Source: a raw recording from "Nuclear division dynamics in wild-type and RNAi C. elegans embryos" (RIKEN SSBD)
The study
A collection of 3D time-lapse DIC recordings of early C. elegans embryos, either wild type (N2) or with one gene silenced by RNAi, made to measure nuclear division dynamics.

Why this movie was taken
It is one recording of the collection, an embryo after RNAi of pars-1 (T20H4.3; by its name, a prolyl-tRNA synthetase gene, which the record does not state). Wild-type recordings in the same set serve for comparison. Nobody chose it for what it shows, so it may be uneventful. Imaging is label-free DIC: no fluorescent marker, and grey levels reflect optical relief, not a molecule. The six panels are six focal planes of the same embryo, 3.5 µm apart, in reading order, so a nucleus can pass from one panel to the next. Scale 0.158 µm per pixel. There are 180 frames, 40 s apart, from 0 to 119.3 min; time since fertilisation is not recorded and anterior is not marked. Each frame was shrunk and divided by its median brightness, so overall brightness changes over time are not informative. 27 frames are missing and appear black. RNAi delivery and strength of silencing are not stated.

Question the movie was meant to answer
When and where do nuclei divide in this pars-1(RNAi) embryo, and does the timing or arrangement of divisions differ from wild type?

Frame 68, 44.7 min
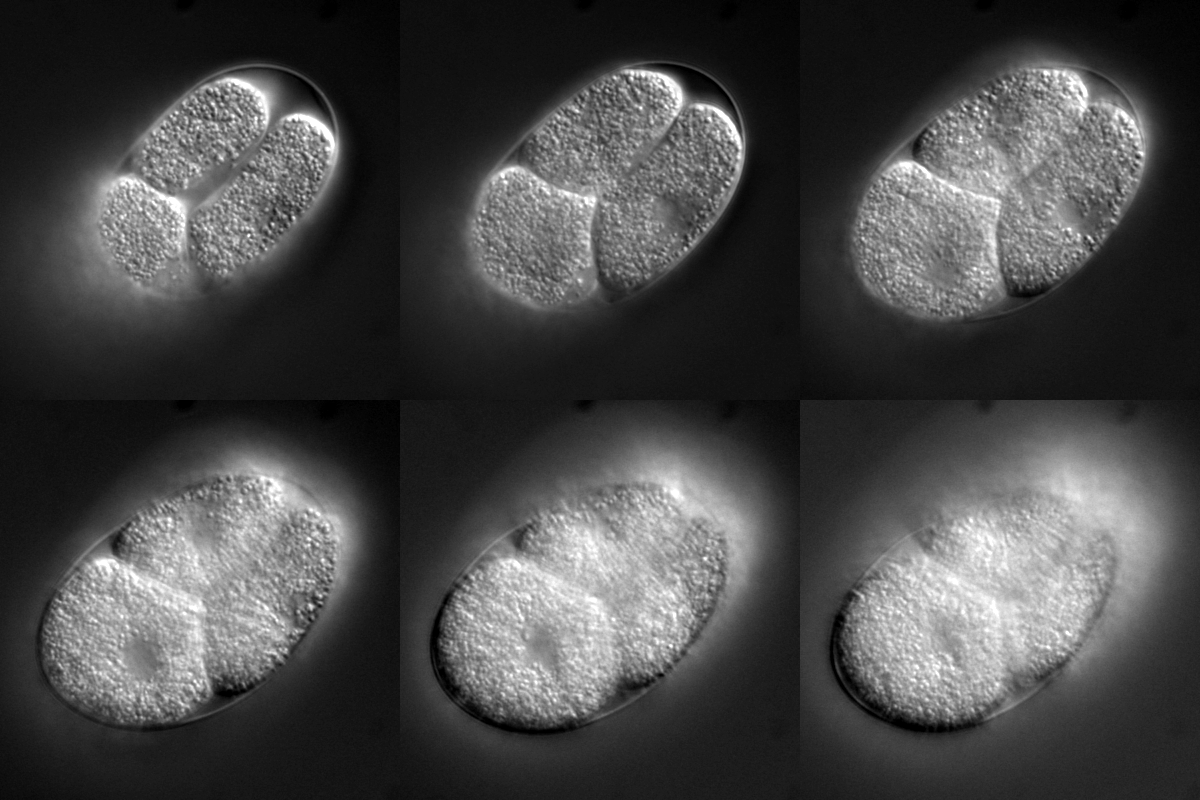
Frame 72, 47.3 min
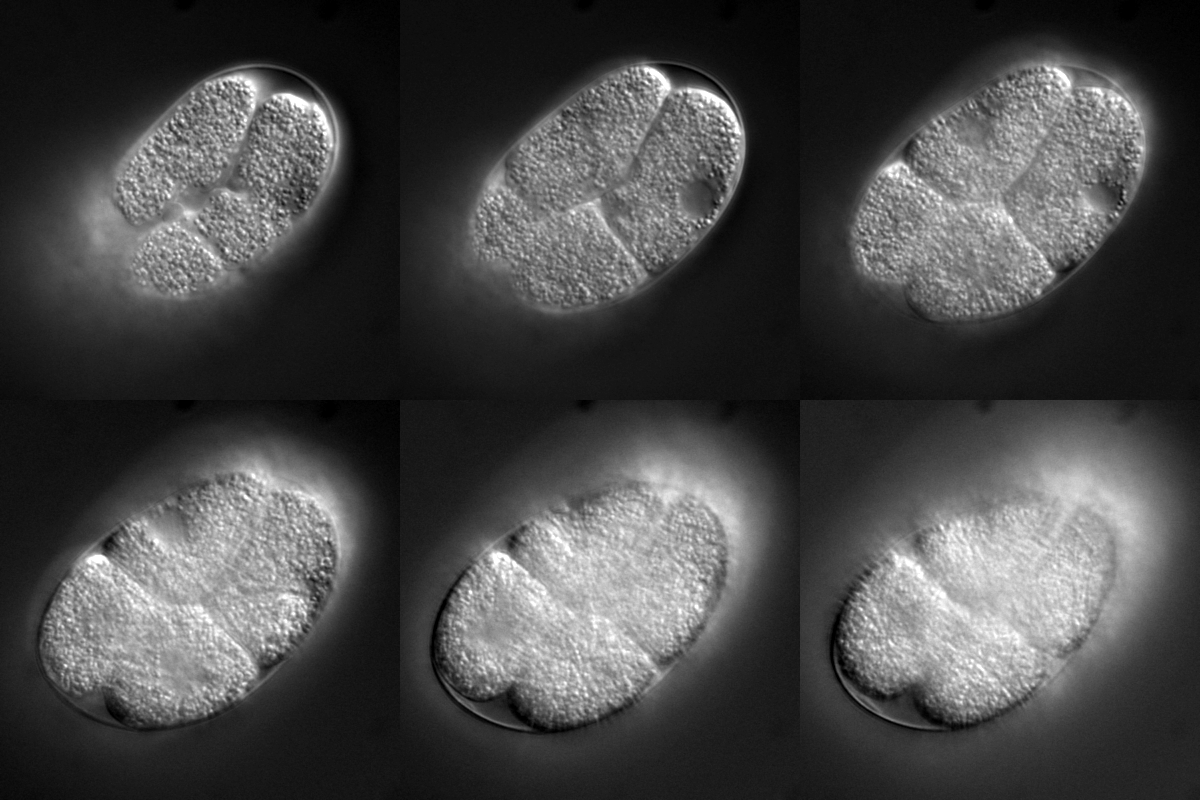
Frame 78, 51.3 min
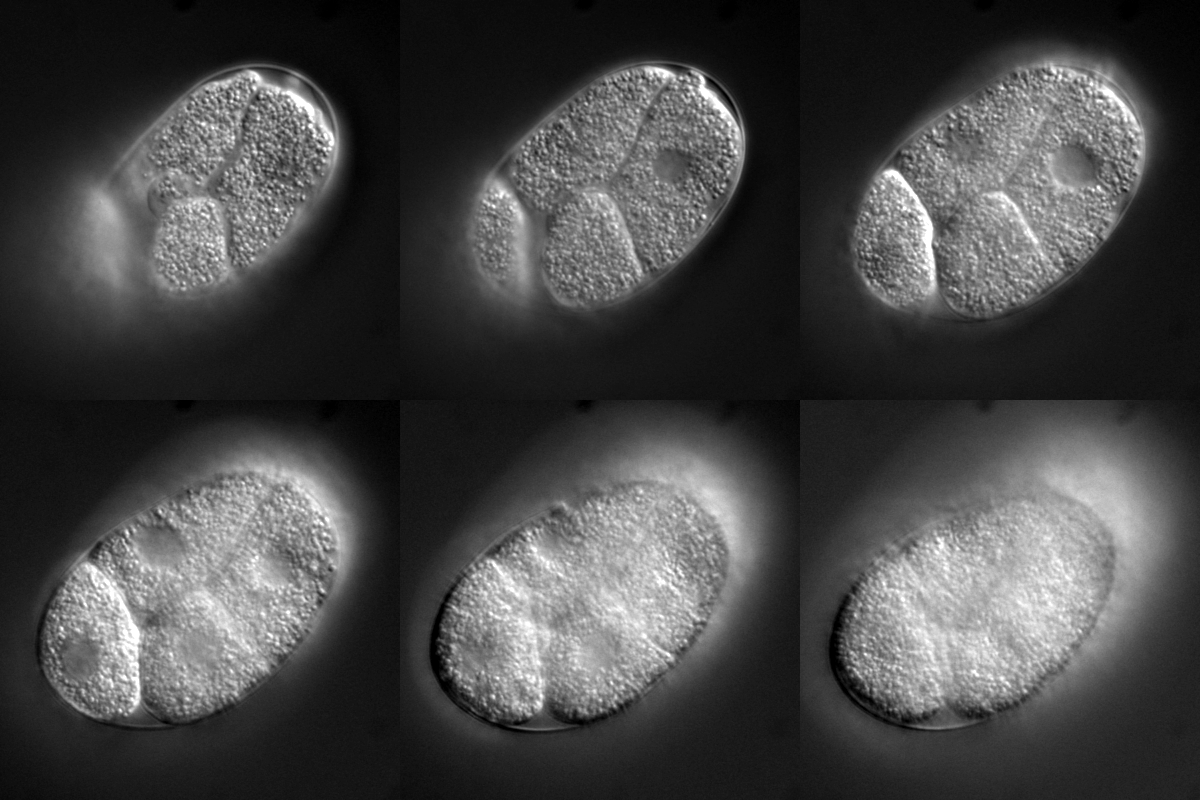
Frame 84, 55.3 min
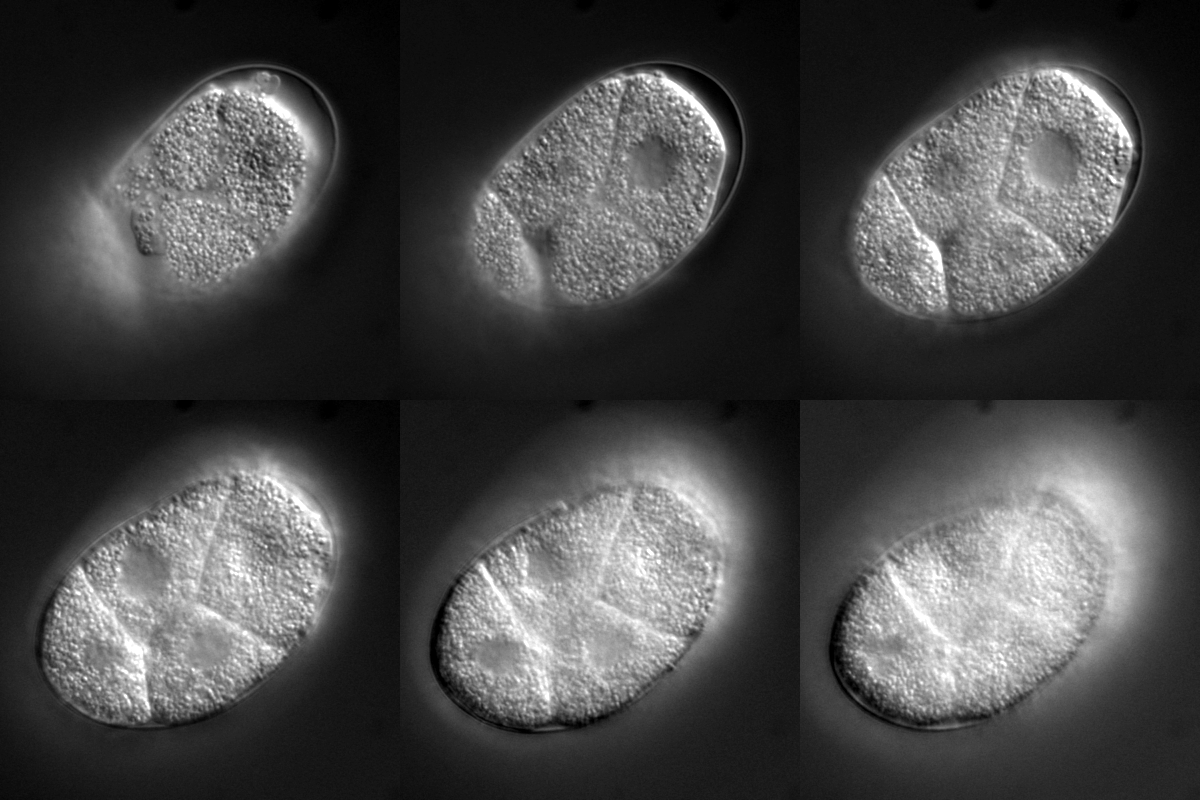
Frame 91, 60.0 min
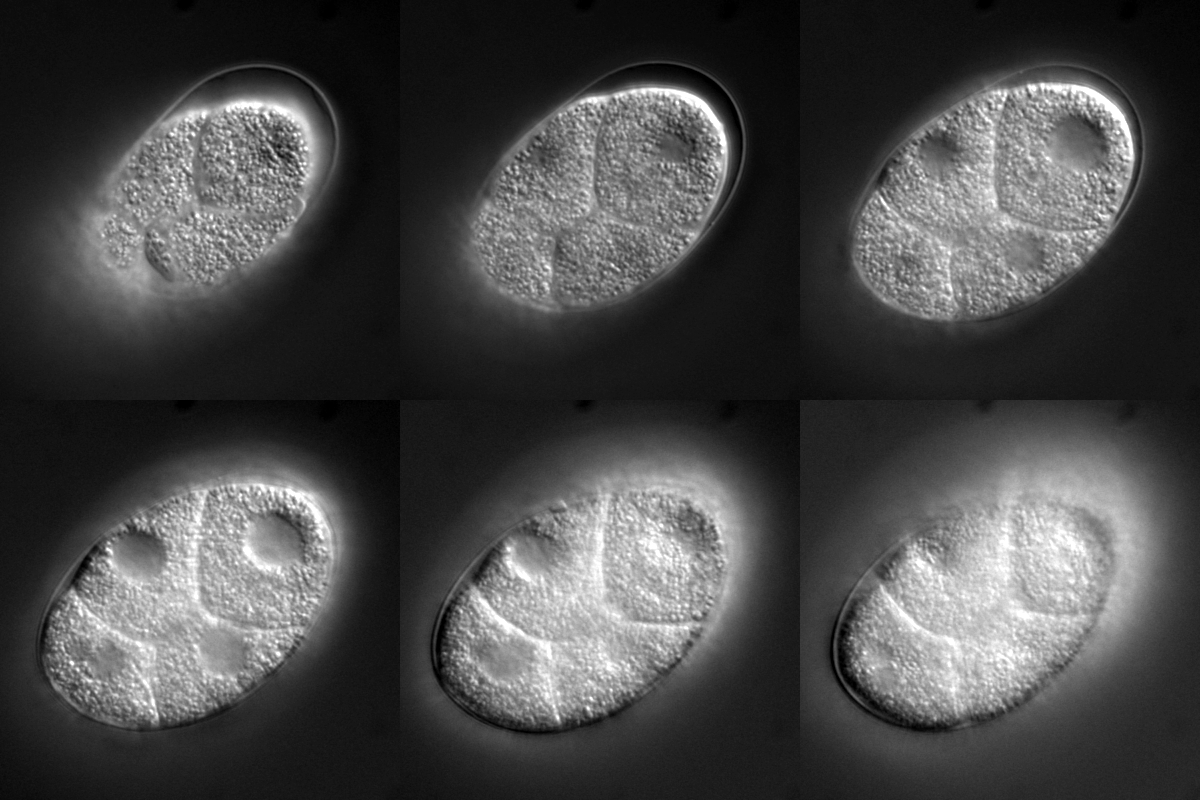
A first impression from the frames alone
Cycle lengthening is graded by lineage: AB least, P2's daughters most. Seen: P1 breaks down about 5 min after AB, and EMS about 9 min after ABa. At the next round AB cells take about 30 min, EMS to MS/E takes about 33-35, and P2 to P3 has exceeded about 40 min with P3's nucleus still visible at the end. The P1 and EMS lags are 2-3 min in wild-type recordings of this set, so the EMS lag grows more than the overall cycle does. The P2-after-EMS lag grows less, from about 4 to 6-7 min. Known: posterior cells cycle more slowly and receive less of some mitotic regulators, and replication checkpoint delay acts more on P1. Inference: cells that start with less of a limiting factor may pay more when resupply is weak. Small differences inherited at each division could also simply add up.

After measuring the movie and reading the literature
Slow embryo; graded posterior slowing not supported
In one worm embryo with a predicted protein-synthesis gene silenced, the early cell cycles that could be timed took about 1.7 to 2 times as long as normal, and once each cell's inherited late start was removed, only one of the measured posterior cells was clearly slowed more than its front counterpart.

The graded-slowing claim needs replicates, checkpoint and polarity tests, and a longer film. None could be run: there is one pars-1(RNAi) embryo, and P3 does not divide before it ends. What could be tested, cycle length with inherited lag removed, came out mainly against the claim.

I timed divisions in this embryo and four wild-type recordings from smoothness maps, nuclear tracks and unprojected DIC planes, to about one frame (40 s). The embryo is slow. AB, P1, ABa/ABp, EMS and P2 take 25.0, 30.0, 26.7, 27.5 and 33.3 min from their mother's division, against 14.8, 16.1, 14.2, 16.1 and 19.7 min in wild type. Lags lengthen too: P1 follows AB by 5.0 min (wild type 0.3-2.0), EMS follows ABa/ABp by 5.9 (2.3-4.0) and P2 follows EMS by 5.8 (3.3-4.0).

A cell born late divides late, however. Fold changes of the cells' own cycles are AB 1.69, P1 1.86, ABa/ABp 1.87, EMS 1.71, P2 1.69, AB granddaughters 2.03, MS 2.05 and E 1.78. Relative to AB cells of the same embryo, P1 is slowed more than in 3 of 3 wild types, which supports the claim. EMS and P2 are each slowed less than in 4 of 4, MS is unchanged, and E is slowed less (one wild type). The EMS result is fragile: nuclear-breakdown timing brings it to the edge of the wild-type range. C may favour the claim, at 2.1-fold or more against one secure wild type, but about 1.8-1.9 against two uncertain ones.

P3 still intact after 40 min carries no weight. Wild-type P3 divides 24-27 min after P2 does, so at 1.7-1.9 times this it would divide after the film ends.

The best reading is broadly uniform slowing plus an extra P1 delay that EMS and P2 inherit as a late start. Preserved relative timing under global slowing is stated in PMC4501849; greater delay of P1 than AB under replication stress is in PMC5058509, which also found P2 most delayed next, unlike here. What is left as new is one embryo's timings. The cause is untested: weak translation, a checkpoint, or a cool or unhealthy embryo would all fit.

MS and E divide within two minutes of each other here, while E lags in the two wild types compared. Two frames are missing at that moment, so this is only a lead.

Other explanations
1) Graded cost, posterior cells most (first reader). For: P1 1.86 vs AB 1.69; C possibly 2.1x or more. Against: EMS/ABa-p and P2/ABa-p each below 4 of 4 WT; E low (1 WT); the largest timed ratio, 2.20, is in an AB granddaughter. P3 censored. About 10%.
2) P1-specific delay of the replication-checkpoint kind. For: P1/AB above 3 of 3 WT; PMC5058509 reports P1 more delayed than AB. Against: that paper has P2 highest in the next round, not seen here. About 15%; can coexist with the best explanation. Untested.
3) A generally unhealthy or cooler embryo, unrelated to pars-1. File names suggest a different recording year from the WT; no temperature record or replicate. Same uniform pattern predicted; concerns cause and cannot be excluded.
4) Reading error. A 2-frame error in ABa/p would bring EMS/ABa-p to the WT range; P2/ABa-p would need about 4 frames. It cannot make the 1.7-2x slowing.

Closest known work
Nearest: PMC4501849 (passages read). States, citing Schnabel 1997 and Nair 2013, that slowing by temperature or mutation lowers division pace globally while relative timings are well maintained. Same: roughly proportional slowing. Differs: its screen excludes AB, P1, ABa, ABp, EMS and P2; the passages returned did not mention pars-1 (supplementary gene lists not seen).
PMC5058509 (passages read): 'delay index' under HU or UV-C; P1 above AB (UV 1.23 vs 1.12), ABa/ABp above AB, most posterior cell highest each round. Same here: P1 above AB, ABa/p above AB. Different: P2 is not highest here.
PMC7255879 (opened): CYB-3 higher in AB than P1 and in EMS than P2; no timing.
PMC7859328 and PMC4152275: abstracts only (PLK-1 inheritance; E-lineage cycle length).
Left as new: only per-cell timings for one pars-1(RNAi) embryo.

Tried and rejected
Nuclear breakdown from low-texture area was rejected as the common landmark because the spindle region is also smooth and P2 lies deep (frames 113-114 are missing there). Automatic detection of large smooth components worked for P0 but its output was cut before other5. Track of the deep ABp granddaughter failed. C in other2 and other4, MS in other2 and other4, and E in other2 and other4 were left out of the ratio table because identities were less secure; using E in those (30 and 31.5 frames) would lower E's fold change to about 1.67, still against the gradient. Picture quota ran out, so later checks are numeric only.
Could processing have produced it? The depth minimum projection, 3.5 µm plane spacing, 40 s sampling and 27 black frames can shift an event by 1-3 frames or swap deep identities. That is enough to blur differences between cells, not to create a 1.7-2x slowing, which is also plain in unprojected DIC planes.

